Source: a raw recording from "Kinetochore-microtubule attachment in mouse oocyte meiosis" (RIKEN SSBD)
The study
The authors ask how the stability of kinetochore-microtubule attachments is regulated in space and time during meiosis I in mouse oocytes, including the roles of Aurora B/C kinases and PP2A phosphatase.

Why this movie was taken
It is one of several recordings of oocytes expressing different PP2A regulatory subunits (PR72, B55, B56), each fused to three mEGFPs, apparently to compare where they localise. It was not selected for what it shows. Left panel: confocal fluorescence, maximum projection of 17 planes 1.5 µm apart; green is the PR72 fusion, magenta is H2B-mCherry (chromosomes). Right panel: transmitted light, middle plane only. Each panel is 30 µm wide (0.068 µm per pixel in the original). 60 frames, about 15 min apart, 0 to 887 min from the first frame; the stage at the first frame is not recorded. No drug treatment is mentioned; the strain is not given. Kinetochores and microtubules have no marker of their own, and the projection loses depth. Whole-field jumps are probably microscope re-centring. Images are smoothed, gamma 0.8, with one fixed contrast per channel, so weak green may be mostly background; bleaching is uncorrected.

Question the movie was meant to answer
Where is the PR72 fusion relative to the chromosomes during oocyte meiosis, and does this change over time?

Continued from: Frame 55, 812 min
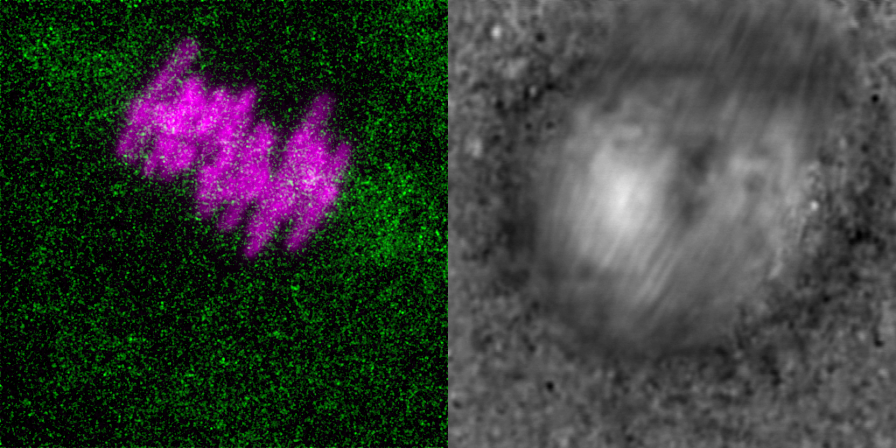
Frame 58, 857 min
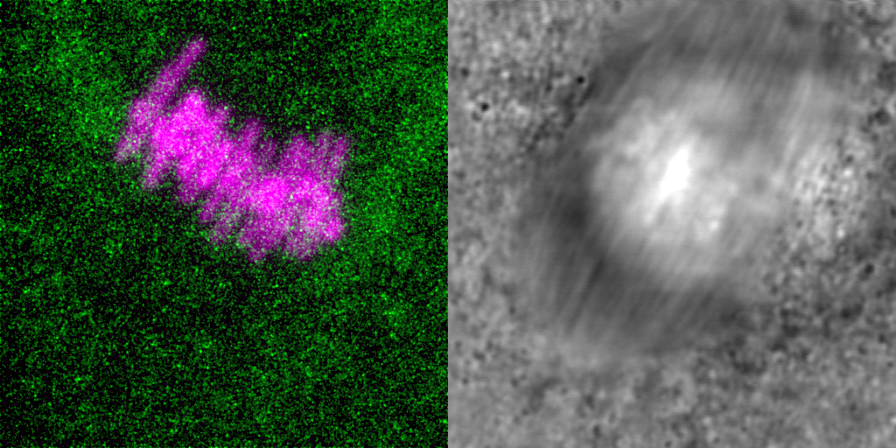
The bivalents draw into a somewhat more continuous plate, but homologues are still together about 13 hours after envelope breakdown. Rotation has nearly stopped. The cleft near one plate end closes by 842 min, although the set's overall depth along the spindle axis, including projecting rods, stays near 11-12 µm. At 857 min H2B-mCherry is brightest along much of the midline, with fainter, finger-like tips on both sides. This fits bivalents pulled toward opposite poles while still joined; separated homologues should leave two groups.

One rod lags, projecting toward one pole throughout and reaching nearly 10 µm by 857 min; another projects toward the same pole at the opposite plate end at 842 min but less by 857 min. The long rod may be a strongly stretched bivalent or two bodies end to end. Such imbalance could help sustain a checkpoint delay, which is unmeasured.

The PR72 fusion appears stronger at 857 min, including over the spindle, but H2B and transmitted light also brighten. A focus or imaging change is therefore likelier than recruitment. PR72 remains strongest in cytoplasm beside the plate ends, without consistent chromosomal foci.

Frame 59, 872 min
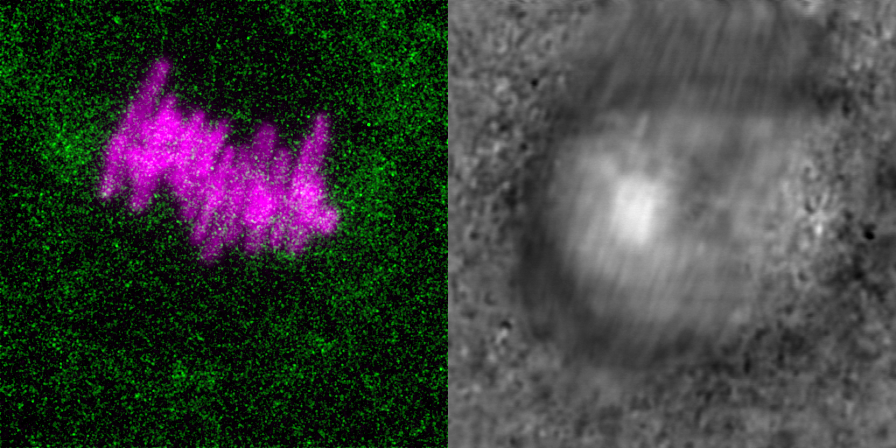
The bivalents lose some of the evenness gained by 857 min, and homologues remain paired more than 13 hours after envelope breakdown. H2B-mCherry still marks one continuous band, about 11-12 µm deep along the rods including its projecting tips. The long rod at one plate end stands out less from its neighbours, but another again projects about 3 µm toward the same pole at the opposite end, as one did at 842 min. Individual bivalents are probably still shifting as opposing kinetochore pulls change, although tilt in depth could contribute. Both edges are jagged and there is no gap along the midline, so this is not anaphase.

Rods, plate and transmitted-light streaks turn together by roughly 10°, so the spindle or whole oocyte has resumed slow rotation.

The PR72 fusion's signal over the spindle falls back somewhat, supporting the view that its rise at 857 min was an imaging change. It remains strongest in cytoplasm beside the plate ends; speckles over chromosomes form no consistent foci.

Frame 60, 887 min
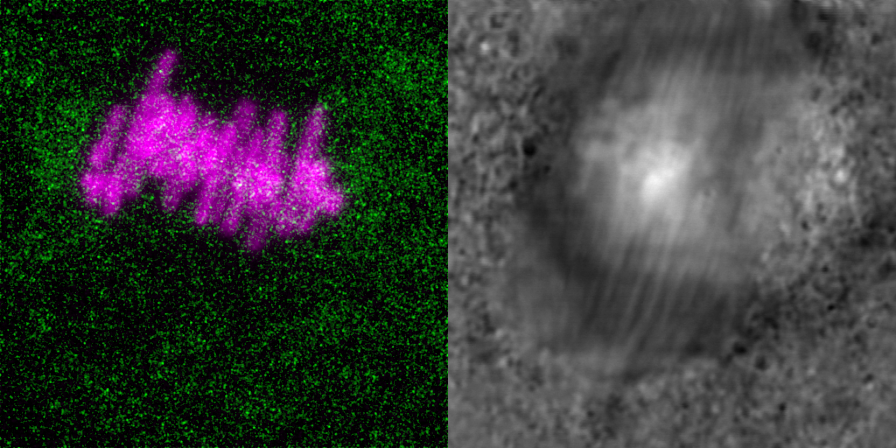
The recording ends with homologues still paired about 13.5 hours after envelope breakdown, in a metaphase-like plate that is loosening again. H2B-mCherry marks a set that widens slightly, from about 16 to 17-18 µm, while its depth along the rods stays near 12 µm. At one end, a rod about 7 µm long now stands partly apart from its neighbours; gaps between rods also open near the other end. All these gaps run parallel to the rods, so bivalents are separating sideways from one another, not homologues from each other. A small turn in depth could contribute.

The transmitted-light streaks sharpen and extend several micrometres beyond the chromosomes on both sides, where no H2B lies, so a spindle probably persists. No anaphase was seen, but the cause of the delay is untested.

The PR72 fusion remains strongest beside the plate ends and is about half as bright on the poleward sides of the plate. Its signal over the chromosomes is intermediate and without foci, probably from overlapping cytoplasm. Across the movie it changes from nuclear exclusion to entry after breakdown, without clear chromosomal enrichment. Its overall signal has fallen to roughly a third of that after breakdown, through bleaching or loss of protein, so weak kinetochore binding would be hardest to see now.

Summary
The oocyte resumes meiosis and builds a spindle, but does not separate its homologues. At 0 min an intact germinal vesicle largely excludes the PR72 fusion. The envelope breaks down between 60 and 75 min, probably driven by Cdk1, and PR72 enters as chromatin condenses. By 165 min chromosomes spread outward, then surround an open centre (180-210 min), probably around an early microtubule ball. From 316-331 min many bivalents become parallel rods, as expected when microtubules pull paired homologues toward opposite poles while chiasmata hold them together.

Alignment is slow and reversible. Outlying bivalents join a broad plate by 571 min, which is thinnest at 646 min (about 9 µm), then loosens and tightens modestly and repeatedly while the spindle or whole oocyte rotates and bivalents slide past one another. At 887 min, about 13.5 hours after breakdown, the set remains one jagged band about 12 µm deep, with transmitted-light streaks extending beyond it. No anaphase is seen; persistent attachment errors could explain this, but neither attachments nor checkpoint activity is measured.

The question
The movie answers partly. PR72's location does change: it is mainly cytoplasmic and weak over the intact nucleus at 0 min, then reaches roughly cytoplasmic level in the former nuclear space at 75 min. Later it is mostly weaker around the chromosomes and spindle than in cytoplasm beside the plate (421, 722 and 842 min).

It shows no consistent chromosomal foci, whether bivalents are separated and stretched (331 min) or gathered into a plate (646 and 887 min). This argues against strong, stable centromere enrichment before anaphase; in a B56 oocyte of the same dataset the fusion is clearly brighter on chromosomes late in the recording. Weak or brief binding remains possible, because the signal is noisy and falls to about a third by the end, projected cytoplasm overlaps chromosomes and kinetochores are unmarked. Anaphase and meiosis II are not covered.

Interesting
1. Anaphase is absent despite a probable bipolar spindle. Sister oocytes with the same fusion vary: one entered anaphase about 7 hours after breakdown, one probably only after about 13.5 hours, and one still had a single plate at about 14 hours. PR72 expression therefore does not block anaphase outright. Excess PR72 competing with B56 for PP2A, imaging damage or natural variation could each slow it. Compare uninjected, mEGFP-only and dose-matched B56 oocytes, score cold-stable attachments and Mad2, and inhibit Mps1.

2. PR72 is weaker in the granule-poor spindle zone with no envelope present. It may associate with organelles excluded from the spindle, or the spindle may limit its entry; a droplet lying over the chromosomes could also displace some cytoplasm. The depletion is moderately certain, the mechanism speculative. Compare single planes with free 3xmEGFP, add membrane and tubulin markers, and depolymerise microtubules.

3. Rods are 4-6 µm long at 226-331 min, but some later reach 7-10 µm, suggesting bivalents stretch under prolonged pulling or as cohesion weakens. Confidence is low, because neighbours may overlap end to end. Track labelled kinetochores in three dimensions, measure Rec8, and test whether nocodazole shortens the rods.

